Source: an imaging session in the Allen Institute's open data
# One step closer: neurons in motor cortex tell two similar drinks of water apart

A mouse drew a water spout towards its mouth using the activity of a single neuron in its motor cortex. The spout moved in steps of 0.7 mm and usually stopped after nine. Now and then it slipped in a tenth before the mouse began to drink. The water was the same and the number of licks was the same, but nearby cells treated these as different events. One neuron answered all 13 overshoots with about five seconds of intense activity, and did something comparable on only one of the 47 ordinary rewards. Other neurons did the opposite.

That accident is the clearest result of this session, and it sets the theme. Cells that look like reward cells on average turn out to care about how the water is obtained: how near the spout is, whether the mouse is licking, and whether it has finished drinking. Even the neuron that controlled the spout stopped bursting during every drink.

## The circuit and the task

Layer 2/3 of motor cortex combines sensory input with signals from other motor areas and feeds the deeper neurons that command movement. Here 26 hand-picked cells were imaged 125 µm below the surface of primary motor cortex, in a head-fixed male mouse nearly seven months old whose excitatory neurons made the calcium indicator GCaMP6s. Activity is given as the percentage by which a cell's fluorescence exceeded its own quiet level. Differences between such values are given in points.

One cell, the conditioned neuron, drove the spout. After a tone, the further its fluorescence rose above a threshold, the faster the spout advanced; noise and a slow default creep added some steps. If the spout covered 6 mm within ten seconds, a lick released water. The apparatus scheduled about 2.5 s of blue light, of unrecorded purpose, starting 2.2 s after a reward or straight after a failure. The next trial could begin only once the neuron had been quiet for half a second. In published work on this task, mice raise the conditioned neuron's activity within tens of trials while most surrounding cells change little (Daie and colleagues, 2026, preprint).

The session comprised four minutes of rest and 86 trials in 25 minutes. Five trials were disrupted by loss of the imaging signal, leaving 60 rewards and 21 failures. The mouse's training history is not recorded, but it typically licked within 0.1 s of the spout's arrival, which suggests it knew the apparatus. It sat in a tube, so running played no part.

## One cell reports an overshoot of less than a millimetre

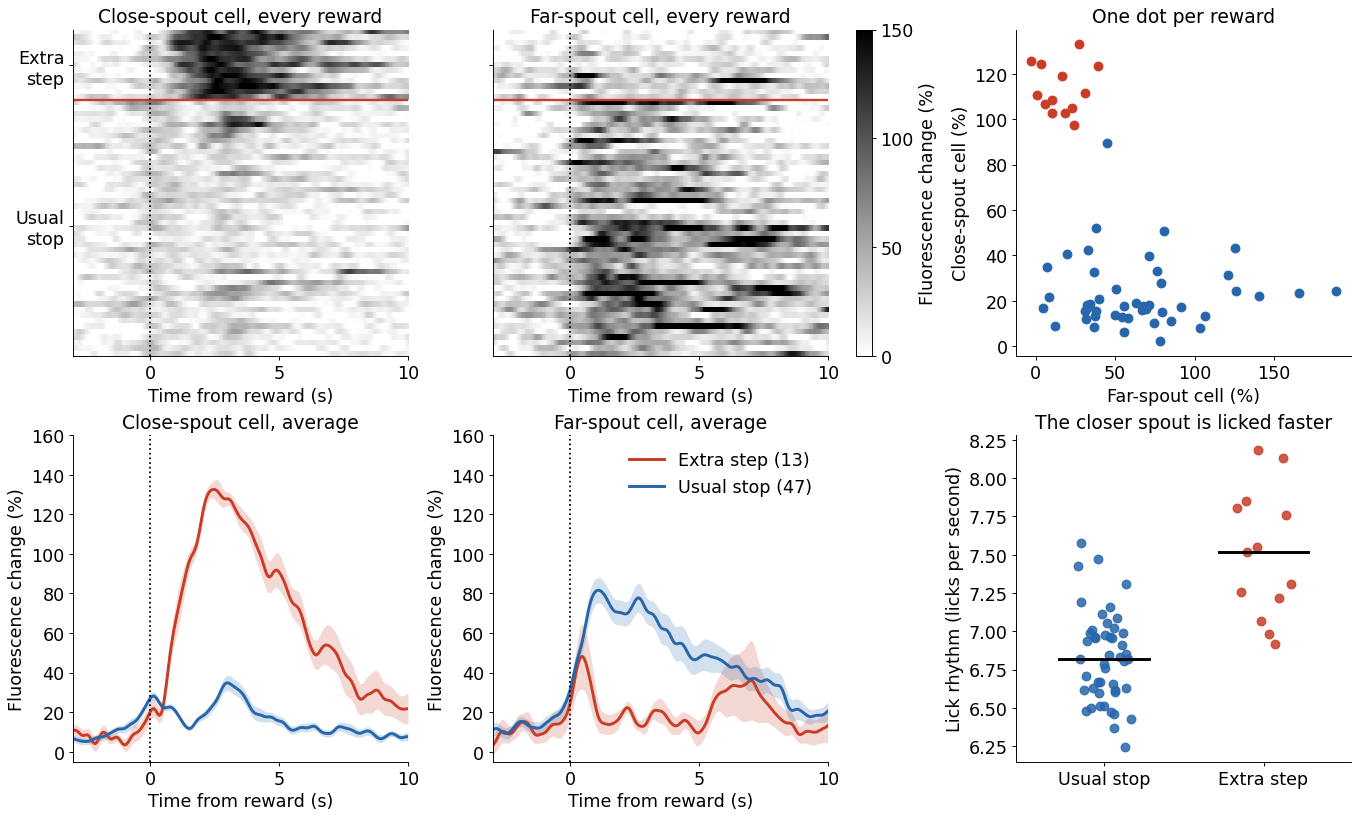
The spout could keep stepping in the brief gap between reaching the reward position and the first lick. On 13 rewards it did so, ending 0.7 to 0.8 mm closer than usual.

The cell that marked these trials, called here the close-spout cell, produced no large events at rest. Between 1.5 and 5 s after an overshoot reward it averaged 113%, and never less than 98%. After an ordinary reward it averaged 23%, and only one such trial passed 60%. Overshoots were scattered from the third minute to the last few, so slow drift cannot explain the split. The link was found by exploration, but it is far too tight for chance (p < 0.000001). A fourteenth overshoot, in one of the disrupted trials, drew the same response.

The response was slow. It typically became large 0.9 s after the reward and stayed so until 6.1 s, some four seconds after the last lick. It did not simply last as long as the spout was close. On three trials the spout stayed in place for 25 to 43 s, and the cell was finished within about ten.

Overshoots were not random. They happened when the conditioned neuron was firing hard and the mouse was a little late to lick. Neither circumstance was enough by itself. On 11 ordinary rewards with a comparably strong burst in the conditioned neuron, the close-spout cell averaged 27%. On 14 with a comparably late lick, it averaged 20%. Movement of the brain under the microscope accounted for only 2 or 3 points of the 90-point difference.

The late start argues against a simple response to the spout's arrival, although contact with the face could still play a part. One guess is that the closer spout triggers a distinct action, such as drawing back, bracing or wiping the mouth, and that this cell takes part in it. No video was available to identify the action.

## The surrounding cells switch with it

A second neuron, the far-spout cell, had the reverse preference. It began to rise at both kinds of reward, then stayed up after the usual stop (64%) and dropped away after an overshoot (16%). In all, nine of the 26 cells distinguished the two kinds of drink, three favouring the overshoot and six the usual stop.

Even without the close-spout cell and the conditioned neuron, the remaining cells identified the kind of drink on held-out trials with 92% accuracy, where chance is 50%. They did so 1.5 to 5 s after the reward, mostly after licking had ended. Just before the spout arrived, the conditioned neuron's neighbours managed only 62%, within the range of shuffled trials. The difference therefore arose mainly after arrival.

The mouse also drank differently. It made 14.6 licks in the three seconds after an overshoot and 14.9 after the usual stop, but it licked the closer spout faster, at 7.5 against 6.8 licks a second (p < 0.0001), in a slightly shorter bout (1.8 against 2.0 s). The brain's own movement gave a second clue. In the first second of an ordinary drink the tissue shifted sideways by about 0.9 µm, against 0.1 µm after an overshoot. That is tiny beside a cell body, but it suggests that the mouse strained towards the usual spout and not towards the closer one. After an overshoot the shift came later, 0.5 against 0.2 µm at two to four seconds, just as the close-spout cell peaked. That fits a separate movement after the drink.

Other work shows that neurons in the tongue and jaw region of mouse motor cortex encode the direction of licking (Mayrhofer and colleagues, 2019). A frontal motor region also coordinates posture, hands and mouth during eating (Huang and colleagues, 2025, preprint). The present cells plausibly belong to a similar description of the body's actions. Averaged over all rewards, both the close-spout and the far-spout cell would have passed for ordinary reward responders.

## Resting activity would have earned about as much water

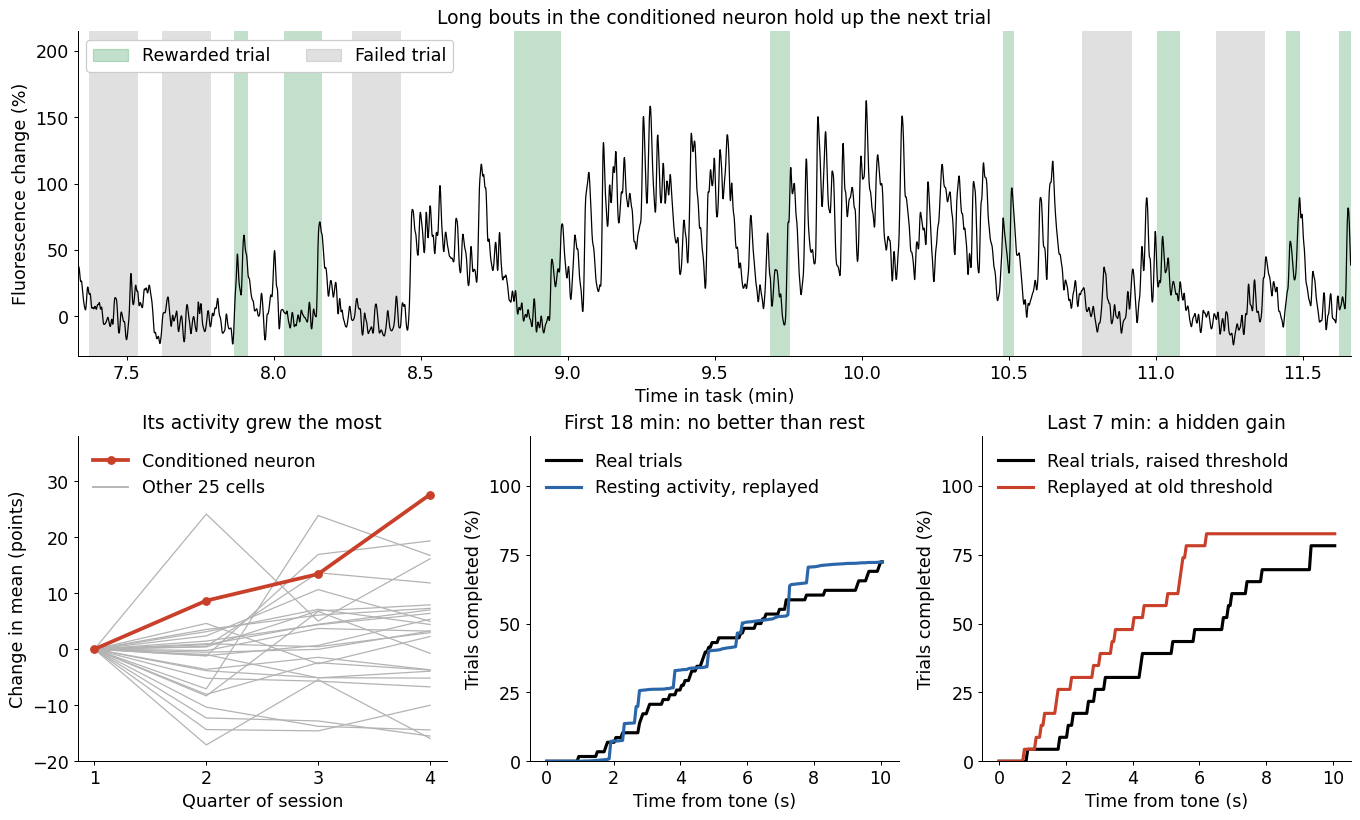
The mouse succeeded on 74% of trials, which looks like skilled control. But the conditioned neuron was already busy at rest, producing about five bursts a minute, often grouped into long bouts, and the experimenter set the threshold during that rest. Replaying its resting activity through the rules of the task earns water on about 70% of trials, with a median trial length of six to seven seconds. During the first 18 minutes of the real task, the mouse succeeded on 72%, with a median of 6.3 s. Given the real activity, the replay reproduces 80 of the 81 real outcomes. Its weakness is that four minutes of rest holds only about 15 trials, too few to exclude a modest advantage in the task.

Much of the neuron's activity was wasted. It averaged 14% during trials and 45% between them. Because each trial had to wait for it to fall quiet, its bouts held up the task for 341 s in total, almost a quarter of the session, and once for 32 s at a stretch.

This need not mean that the tone suppressed the cell. A trial starts only when the neuron is quiet and ends soon after it fires, so the rules themselves push its bouts into the gaps. Artificial activity with the same sizes and time scales, but no knowledge of the task, gives almost the same split, 14% against 44%. The pattern is what a neuron would produce if it followed its own slow rhythm and the task fitted itself around it.

## Its activity grew, with no sign of being aimed at the trial

The conditioned neuron did change. Its mean activity rose from 21% in the first quarter of the session, close to its resting 23%, to 49% in the last. This was the largest increase among the 26 cells; the next was 19 points. Its bursts became more frequent, from 5.9 to 9.5 a minute. Its quiet level rose by only 6 points, so a general brightening explains little of the gain. The growth was uneven, however, and over the first 18 minutes alone it was not reliable.

Performance hid this change, because the threshold was raised at 18 minutes. Afterwards the mouse succeeded on 18 of 23 trials, with a median length of 6.7 s, much as before. At the old threshold the same activity would have finished those trials in 4.0 s, faster than the earlier trials (p = 0.02). Discounting the rise in quiet level makes this 4.8 s, and the advantage becomes marginal (p = 0.05).

The extra activity was not confined to where it paid. From the first quarter to the last it rose from 10% to 25% within trials, and from 30% to 60% between them. Replayed without regard to the real tones, the late activity earns water on 80% of trials, as often as the mouse did (78%). Activity in the final second before reward showed no reliable trend. This differs from the published average, in which growth is concentrated around that final second (Daie and colleagues).

One interpretation is that reward made the neuron's bouts, or whatever behaviour accompanies them, more likely at all times, without tying them to the tone. That would be a crude early form of learning. A gradual change in the mouse's posture or arousal could produce the same result, and one session without an unrewarded comparison cannot separate the two.

## The conditioned neuron pauses for every drink

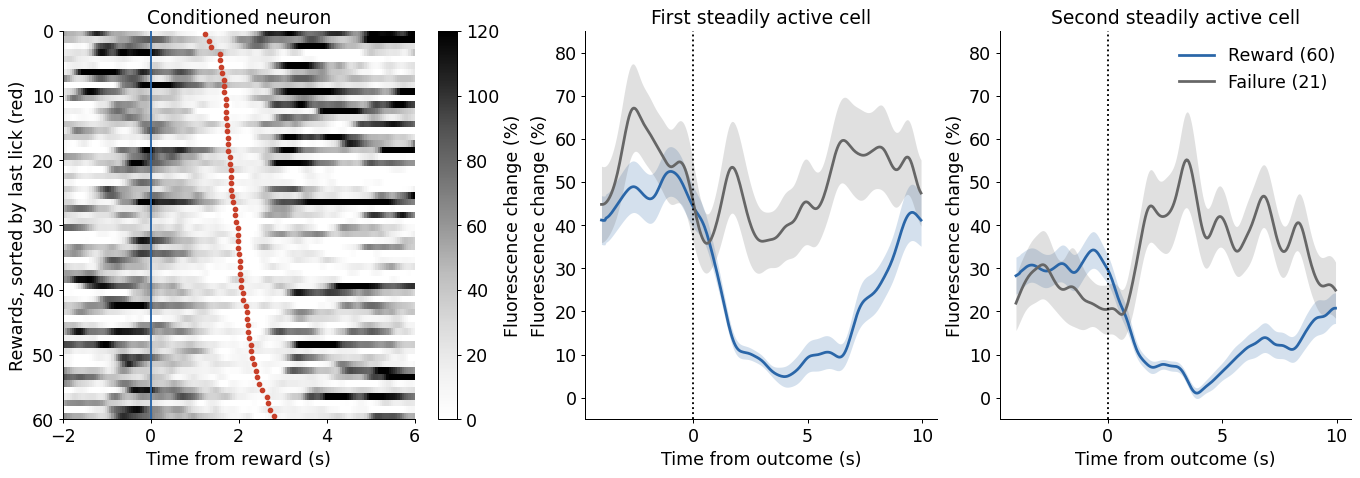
The most dependable influence on the conditioned neuron was drinking. Across 60 drinks, from 0.3 s after the reward to the last lick, it did not start a single burst. That is 101 s of licking in which its average rate predicts about 15. Its fluorescence fell from 57% just before the reward to 9% two seconds later, whereas after similar activity with no drink it stayed at 45%. In the 1.5 s after the last lick it produced 23 bursts.

Activity returned within five seconds on 37 of the 60 rewards, typically 0.9 s after the last lick. Longer drinks delayed the return (rank correlation about 0.5). This argues against a fixed recovery period after the burst that won the water. It also argues against a response to the blue light, which came at a fixed time and drew no comparable response after failures.

Two other cells, both active much of the time at rest and in the task, were switched off for longer. Between two and five seconds after a reward, one had fallen from 46% to 8% and the other from 30% to 5%. They had recovered halfway only after eight to nine seconds, by which time the next trial had often begun. After failures they stayed active, at 40% and 44%. The first also dropped by 20 points after bouts of licking that brought no water, so the act of licking seems to be at least part of the cause.

One possible mechanism is competition between motor states. The circuits active in drinking may recruit local inhibition or withdraw the input that sustains these three cells; inhibitory neurons were not imaged. Whatever the cause, the conditioned neuron was active as the spout arrived and quiet while the water was drunk. Plasticity driven by the drink itself would probably need a lingering trace of the earlier burst.

## Three cells fire as the spout comes within reach

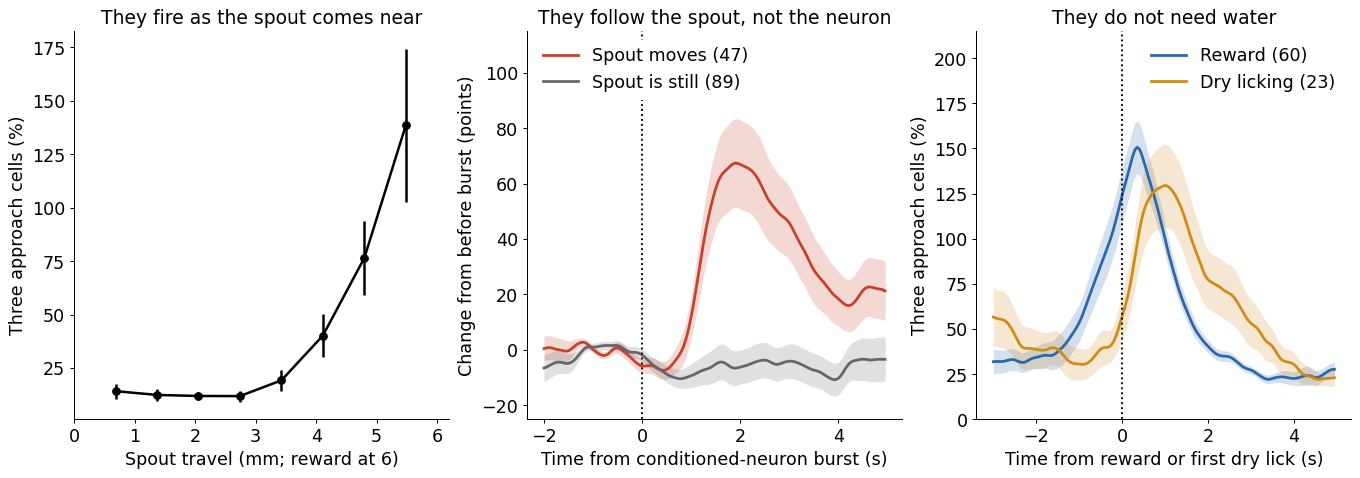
Three neighbours rose strongly before reward, and so might seem to help drive the conditioned neuron. They actually came after it. When the conditioned neuron burst during a trial and moved the spout, they rose by 54 points, reaching half their peak 1.2 s later. Most such bursts soon led to a drink; after the others, the rise was about half as large. When it burst between trials and the spout stayed still, they did not rise at all (a change of −6 points). The route from the conditioned neuron to these cells probably ran through the outside world.

They depended steeply on distance. At moments with no tongue contact nearby in time, they sat at 12–14% over the first 2.7 mm of travel. They reached 30–40% at 4.1 mm and 76% at 4.8 mm. At 5.5 mm they reached 138%, although only four trials offered such a moment. The dependence held both early and late in a trial, so it was not a measure of elapsed time. It also held in failures: the cells averaged 82% at the end of ten near misses and 14% at the end of ten distant ones.

They were not simple proximity detectors either. When the spout stayed at the mouth after a drink and the mouse was not licking, they averaged only 27%. They rose by 86 points when the mouse licked without getting water, reliably so in two of the three. They were also less than half as active at the start of an overshoot drink as of an ordinary one (70% against 152%), but much of that gap went with the spout's faster approach. It opened before arrival, and ordinary rewards won by a comparably strong burst gave only about 80%.

One account is that they accompany the effort of reaching for a spout at the edge of the tongue's range. Licks that fall short leave no mark on the sensor, so such attempts would look like anticipation. Expectation of water could also contribute, and so could touch: in the published apparatus, a pole on the spout signals its approach to the whiskers (Daie and colleagues). Whatever drove them, they acted as a group only in the task. The two most closely matched had a correlation of 0.70 during the task and 0.16 at rest, and one of them produced no large events at rest. Their moment-to-moment noise was independent, so they were not one cell counted twice.

## The rest of the population shares events but little else

Nearly every cell, 24 of 26, changed its activity at some stage of the trial. Seventeen rose in the first second after reward, but only seven by more than 30 points. The smaller rises may partly reflect light from surrounding axons and dendrites. One of the strong responders rose as much for dry licking as for a real drink (58 against 50 points), another sign that movement may explain much of what looks like reward.

Six neighbours of the conditioned neuron rose at the start of a trial, two of them reaching half their peak about a quarter of a second after the tone. One of those two responded more after a rewarded trial than after a failure (19 against 8 points). The spout withdraws just before the tone, and withdraws further after a reward, so this may be a response to its departure.

Otherwise the cells were largely independent. The typical pair had a correlation of 0.07 during the task and 0.06 at rest, and in the task no cell's correlation with the conditioned neuron exceeded 0.15. Its long bouts were therefore not waves of arousal sweeping the whole sampled population, although partners could easily lie among the many cells that were not measured.

## What this session can and cannot say

These are observations on 26 selected cells in one mouse, so the fractions do not describe motor cortex as a whole. The blue light was probably delivered, since the cells' shared signal stepped up by 2 to 3 points at its start and down again at its end. That is far too small to explain the main responses, but if the light was an active manipulation it may have affected learning.

The firmest results are the split between two kinds of drink, the pause of the conditioned neuron during drinking, and the dependence of the approach cells on the spout. The movements proposed to explain them are guesses. They could be tested by stopping the spout deliberately at each of the two positions while filming the face and paws.

